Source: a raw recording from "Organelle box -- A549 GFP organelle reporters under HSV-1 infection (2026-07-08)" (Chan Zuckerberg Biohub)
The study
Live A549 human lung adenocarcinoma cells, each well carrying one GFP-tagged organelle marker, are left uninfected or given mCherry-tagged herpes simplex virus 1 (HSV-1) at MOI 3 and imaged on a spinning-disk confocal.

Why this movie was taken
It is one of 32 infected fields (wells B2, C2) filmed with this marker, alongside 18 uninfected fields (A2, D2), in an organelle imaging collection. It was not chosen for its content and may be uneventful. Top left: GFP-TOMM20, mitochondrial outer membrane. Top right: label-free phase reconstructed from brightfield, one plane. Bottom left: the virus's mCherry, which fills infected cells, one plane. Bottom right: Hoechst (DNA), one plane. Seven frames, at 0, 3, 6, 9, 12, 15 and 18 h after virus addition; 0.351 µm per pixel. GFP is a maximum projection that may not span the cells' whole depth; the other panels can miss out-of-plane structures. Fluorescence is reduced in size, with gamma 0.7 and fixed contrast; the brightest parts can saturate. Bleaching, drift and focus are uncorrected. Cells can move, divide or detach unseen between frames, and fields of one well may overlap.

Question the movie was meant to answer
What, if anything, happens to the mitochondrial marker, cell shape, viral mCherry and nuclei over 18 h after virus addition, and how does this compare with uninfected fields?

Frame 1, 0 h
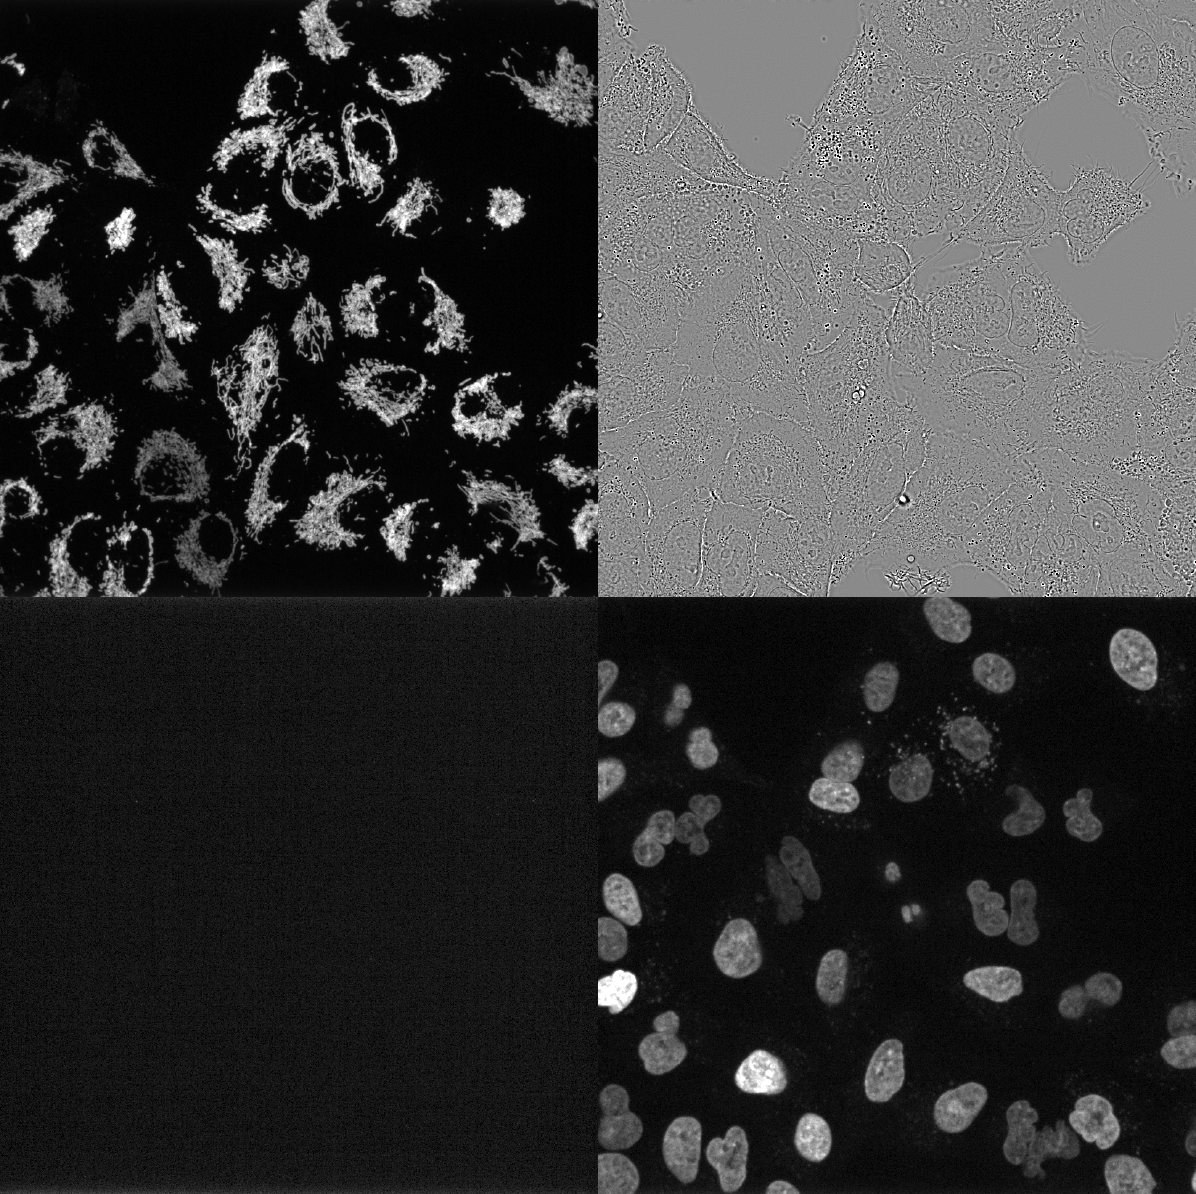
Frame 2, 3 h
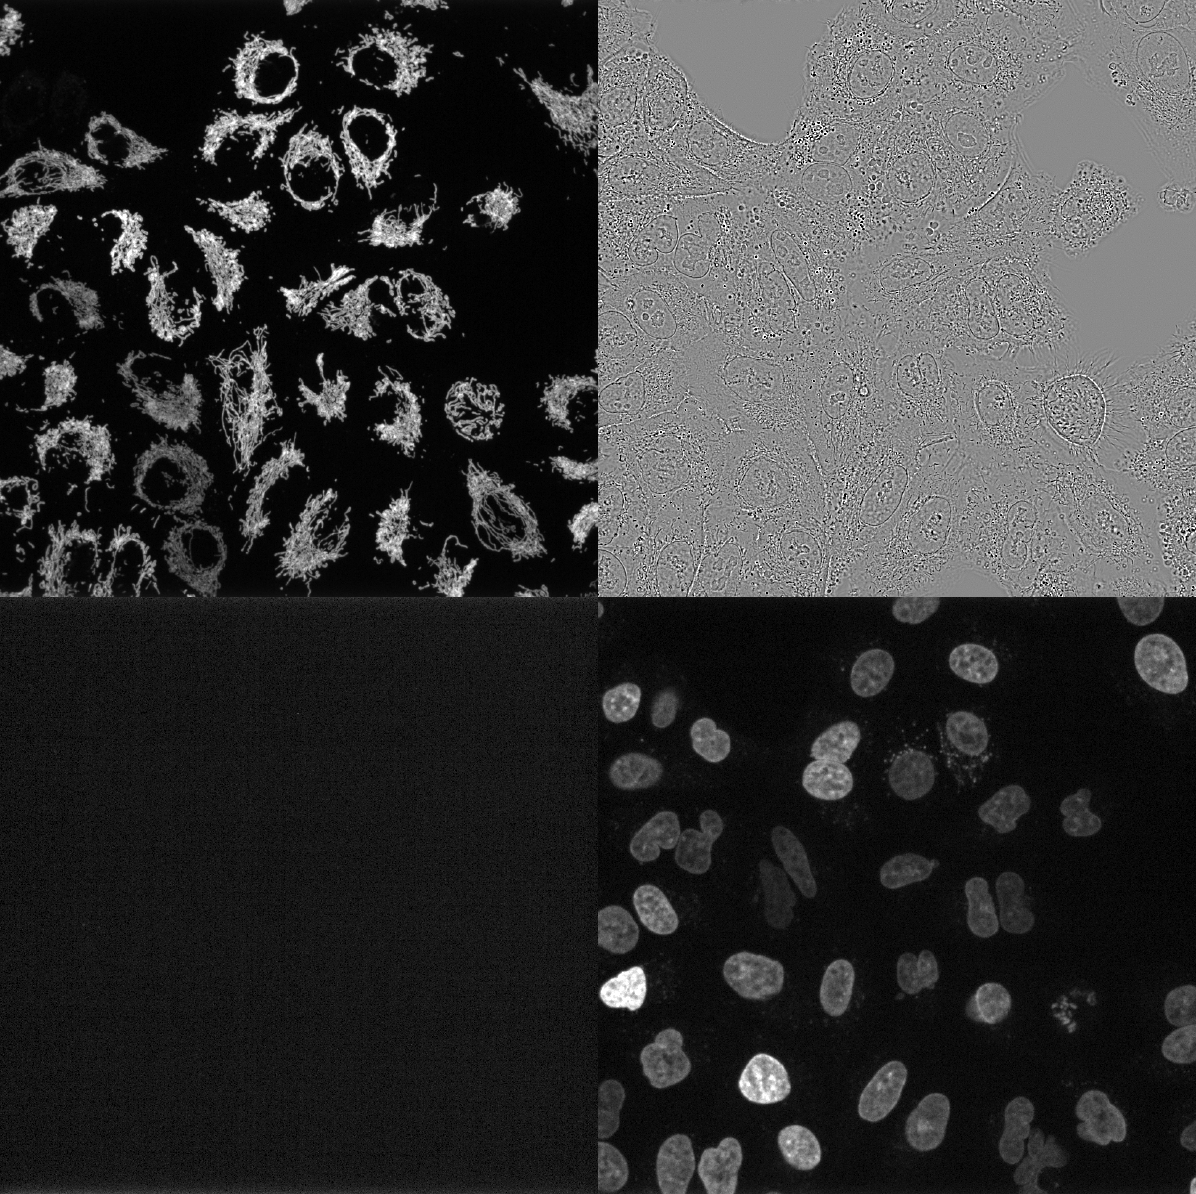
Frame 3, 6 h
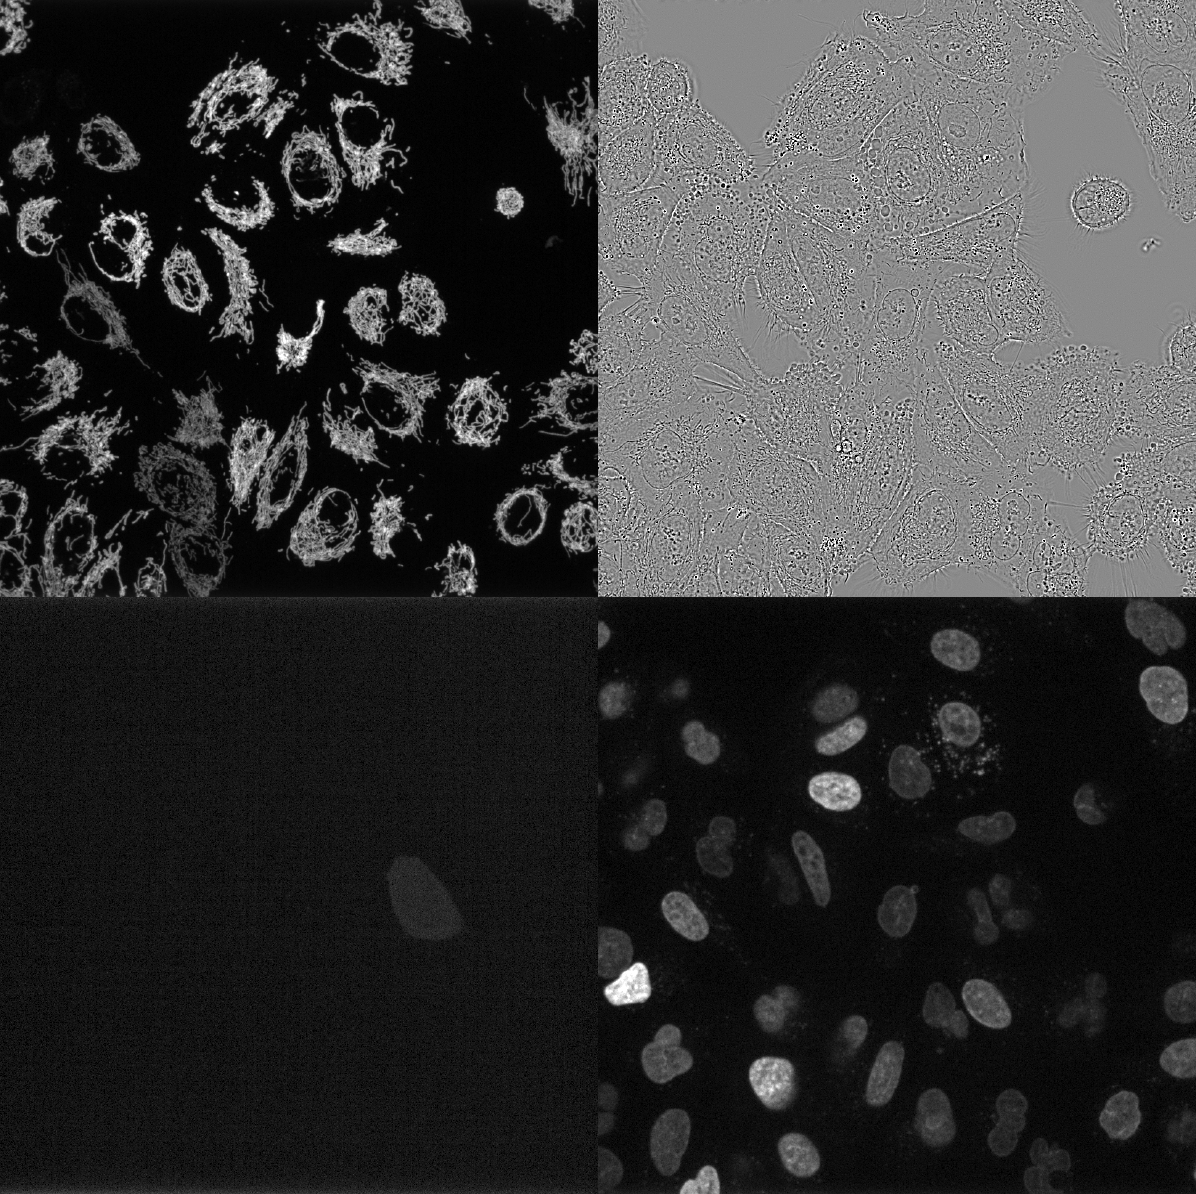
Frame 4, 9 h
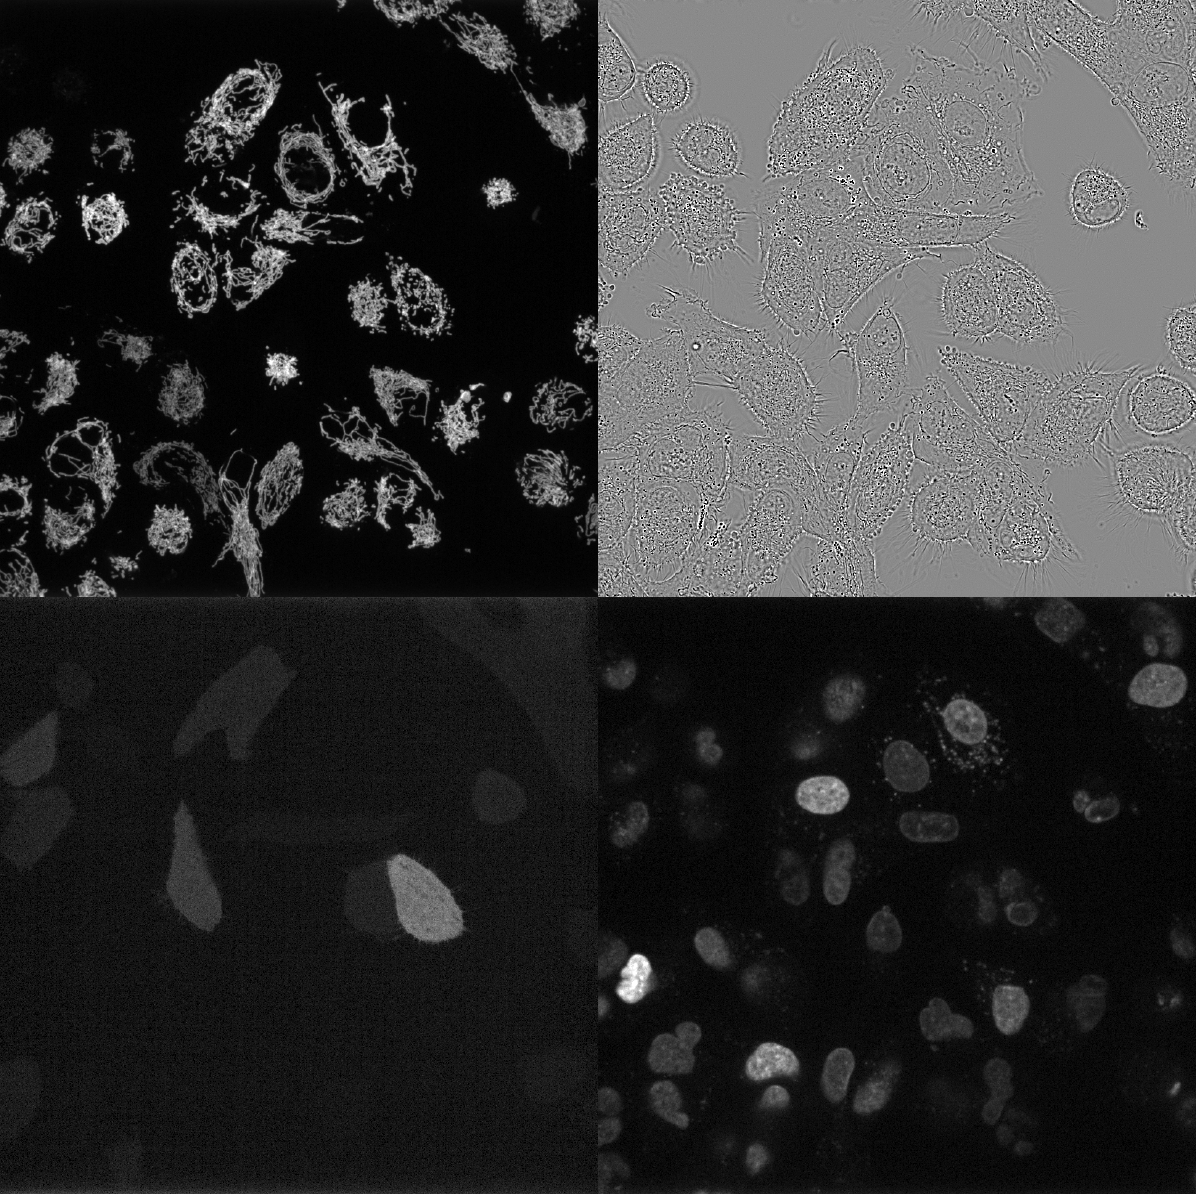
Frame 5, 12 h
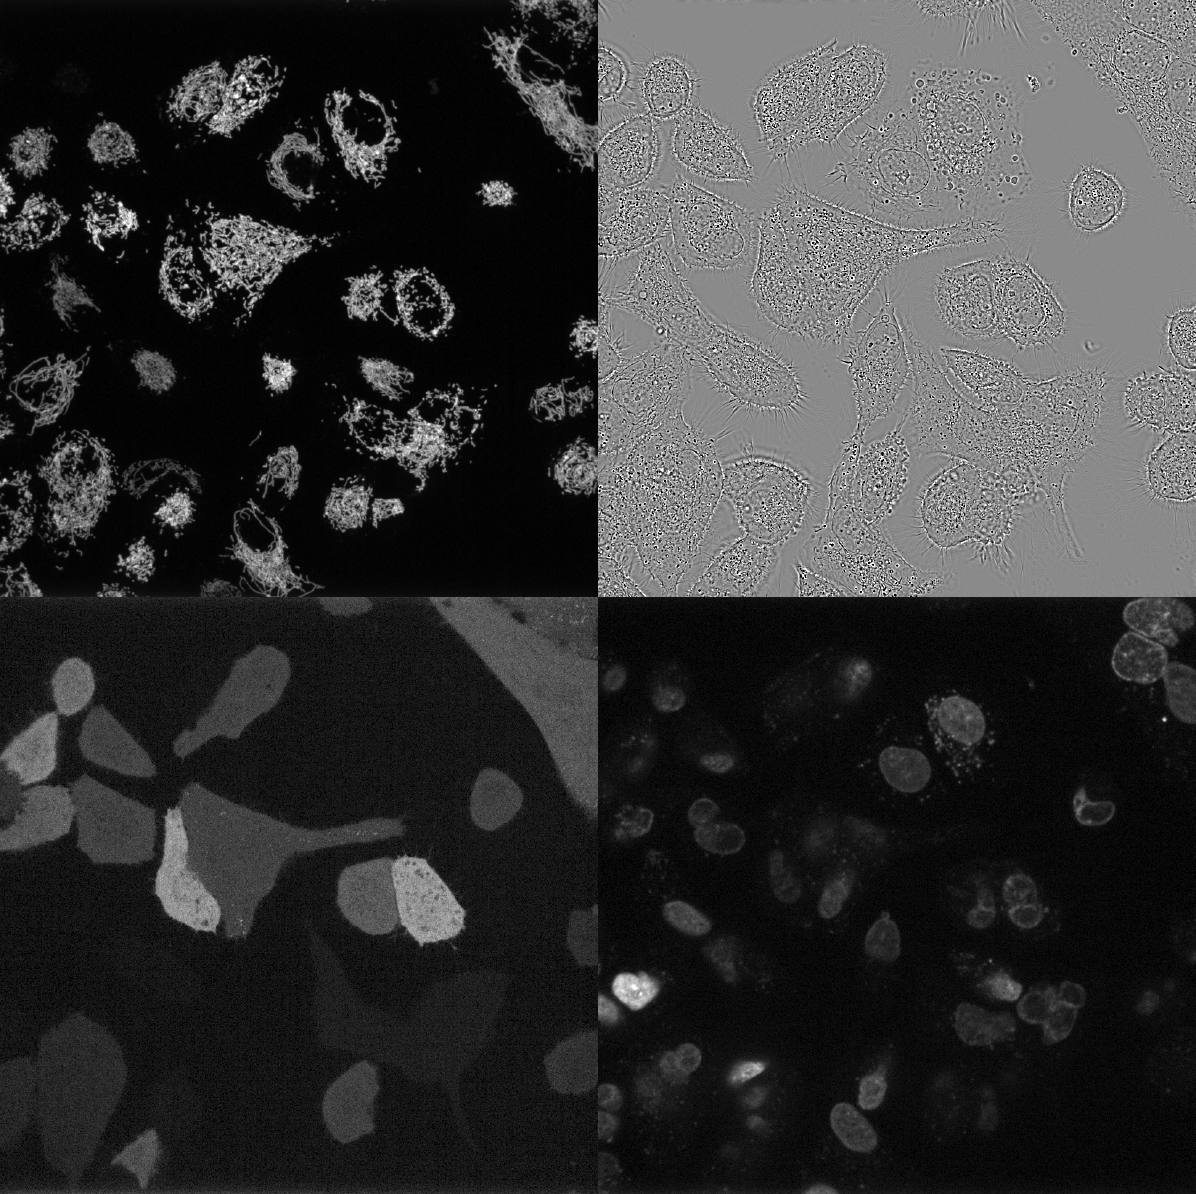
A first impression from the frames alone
Mitochondria lengthen across the sheet before most cells show viral reporter, then break up. Seen: threads become longer and better separated by 3-6 h while mCherry is absent or confined to one cell; rods and dots dominate by 15 h. The notes put small fragments at about 21% at 0 h, 14% at 6 h and 29% at 15 h, with the same dip in two other infected fields and none in uninfected ones. Known: stress-induced hyperfusion and HSV-1-associated elongation have both been reported. Inference: a response to virus entry, immediate-early products, innate signalling or something in the inoculum comes before fission. The early lengthening differs more from controls than the late breakup. Retraction could also pull threads straight, but lengthening is already visible at 3 h, before the sheet clearly loosens.

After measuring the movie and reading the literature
Mitochondria lengthen before HSV-1 reporter, then shorten
In three of three filmed fields of lung cells given herpes virus, mitochondria were longer at six hours, while most cells still lacked the virus's red reporter, and then shortened again; none of three uninfected fields showed this rise and fall.

What is missing comes first: no mock-inoculum or inactivated-virus field exists here, cells were not tracked automatically, and three infected and three control fields from two wells each were opened. Cause and mechanism are therefore untested.

At 0 h, A549 mitochondria are mostly short rods and rings beside the nucleus. In three of three infected fields they became long, looping threads by 6-9 h; the two controls viewed did not over that time. Rods and dots were seen later in the main field. Traced length went from 6.1-6.6 µm at 0 h to 7.5-7.9 µm at 6 h and 5.5-5.9 µm at 18 h in 3/3 infected fields; 0/3 controls did this, all staying at 5.4-6.6 µm. The gain to 6 h exceeds controls by 1.3 µm (p=0.026, uncorrected for six times). At 3 h there is no significant difference (p=0.31), and one control also rose. The first reader's use of 3 h to set aside retraction thus fails.

Several measurements weaken the finding. Per cell, the branch-length gain at 6 h is 6% and includes zero, or 9% after adjustment; the end-density dip is not significant after adjustment. Infected fields start slightly longer. Late traced length is clearly below 0 h in only one of three fields, whereas unlinked branches show the late shortening more strongly than the early gain.

Maximum projection could contribute: crossings can join threads falsely, and rounding adds overlap. But unlinked branches lengthen too, length rises in all crowding classes, and blur, dimming and saturation act in the wrong direction or weakly for branch length.

At 6 h, 90-95% of traced length lay in reporter-negative areas, and was long. At 9 and 12 h, negative areas had longer threads than positive ones in 3/3 fields (7.6-8.1 v 5.6-6.4 µm at 9 h); at 15-18 h the gap is unresolved. Negative areas also shortened with time. In hand-picked patches, one cell was faintly red with loops at 6 h and dotted at 9 h, and one cell never red stayed long to 18 h. This is association, at 3 h sampling, with an uncharacterised reporter.

The nearest opened paper, PMC11045090, reports HSV-1 elongation at 4-12 hpi in fixed cells and cites later fragmentation; PMC9262197 and PMC7948757 report elongation, PMC8609356 fragmentation. New here is the live course and its relation to reporter at 9-12 h. Transient translation shutoff causing stress hyperfusion is one untested idea. This is a new case of a known kind.

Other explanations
1. Inoculum, medium change or paracrine effect, about 15%. For: sheet-wide in reporter-negative areas. The record does not say that controls got mock inoculum. Not excluded.
2. Retraction straightening or unmasking existing threads, about 15% as main cause, likely contributory. For: adjusted end dip is not significant. Against: length rises in all three crowding classes (0 to 6 h: 5.6 to 7.7, 7.1 to 8.9, 5.9 to 6.6; controls 4.9 to 5.2, 6.4 to 6.5, 5.8 to 5.8).
3. Projection overlap and tracing through crossings, about 5%. GFP is a maximum projection of unknown depth; aligned threads can be joined falsely, and junctions rise from 20 to 27 per 100 px (main). Against: unlinked branches also lengthen at 6 h, and single long threads are visible. It may explain part of the late branch shortening.
4. Focus, dimming, saturation, about 3%. Infected images sharpen steadily (about 1.07 to 1.20; controls flat); blur lengthens branches, so sharpening should shorten them, though it lowers end density and may feed that dip. Clipping lengthens branches, but saturation falls with time.
5. Cell-cycle arrest with hyperfusion, about 5%. Nuclear counts rise in 3/3 controls and not in 3/3 infected fields; otherwise untested.

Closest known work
Only passages around search words were read in each.
PMC11045090 (opened), nearest: HSV-1 elongates mitochondria at 4 and more at 8 hpi (soft X-ray, MEF); block-face EM length 2.0 to 2.8-2.9 µm at 8-12 hpi; cites fragmentation after 18 h. Same: early elongation, later fragmentation. Differs: separate fixed samples, still long at 12 hpi, and soft X-ray counts rose at 4 hpi, which they considered as possible early fragmentation.
PMC9262197 (opened): timestamp HSV-1, U2OS; elongated, branched at early and late stages. Elongation persists late, unlike here.
PMC7948757 (opened): TOM20 in HFF fixed at 3.5-9.5 hpi; elongated networks at late stages; proposes RIG-I/MAVS.
PMC8609356 (opened): fragmentation in THP-1 v heat-inactivated virus; mentions UL12.5 hyperfusion in mouse.
PMC13585023 (preprint, opened): less long OPA1, fusion restrained; no early elongated phase in passages read.
PMC8036217 (opened): HSV-2 fragments astrocyte mitochondria.
PMC13336329 (opened): review, translation or RNA-synthesis block causes hyperfusion.
PMC6070287 (opened): transient vhs-dependent translation shutoff, then recovery; no mitochondria.
Left as new: the rise and fall in live A549 fields, and shorter threads where the reporter is on at 9-12 h.

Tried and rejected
Unlinked branches are cut at crossings and show a small early effect; linking through crossings shows a larger one, but could join separate aligned threads. A per-cell reporter threshold failed (background percentile was zero) and was replaced by smoothed mCherry at thread positions with a control-derived cut. Reporter contrasts use 100-px blocks, not cells; at 18 h B2_12 has one negative thread, and in medium crowding the gap vanishes or reverses (15 h 7.0 v 7.1; 18 h 5.4 v 7.0). Orientation coherence rises only slightly early and inconsistently, and falls late in 3/3 infected. Width measurement did not run. Edge brightening in mCherry gives some false positives at 0-3 h. Three patches, chosen by me and not at random, were followed by eye across 3 h gaps.

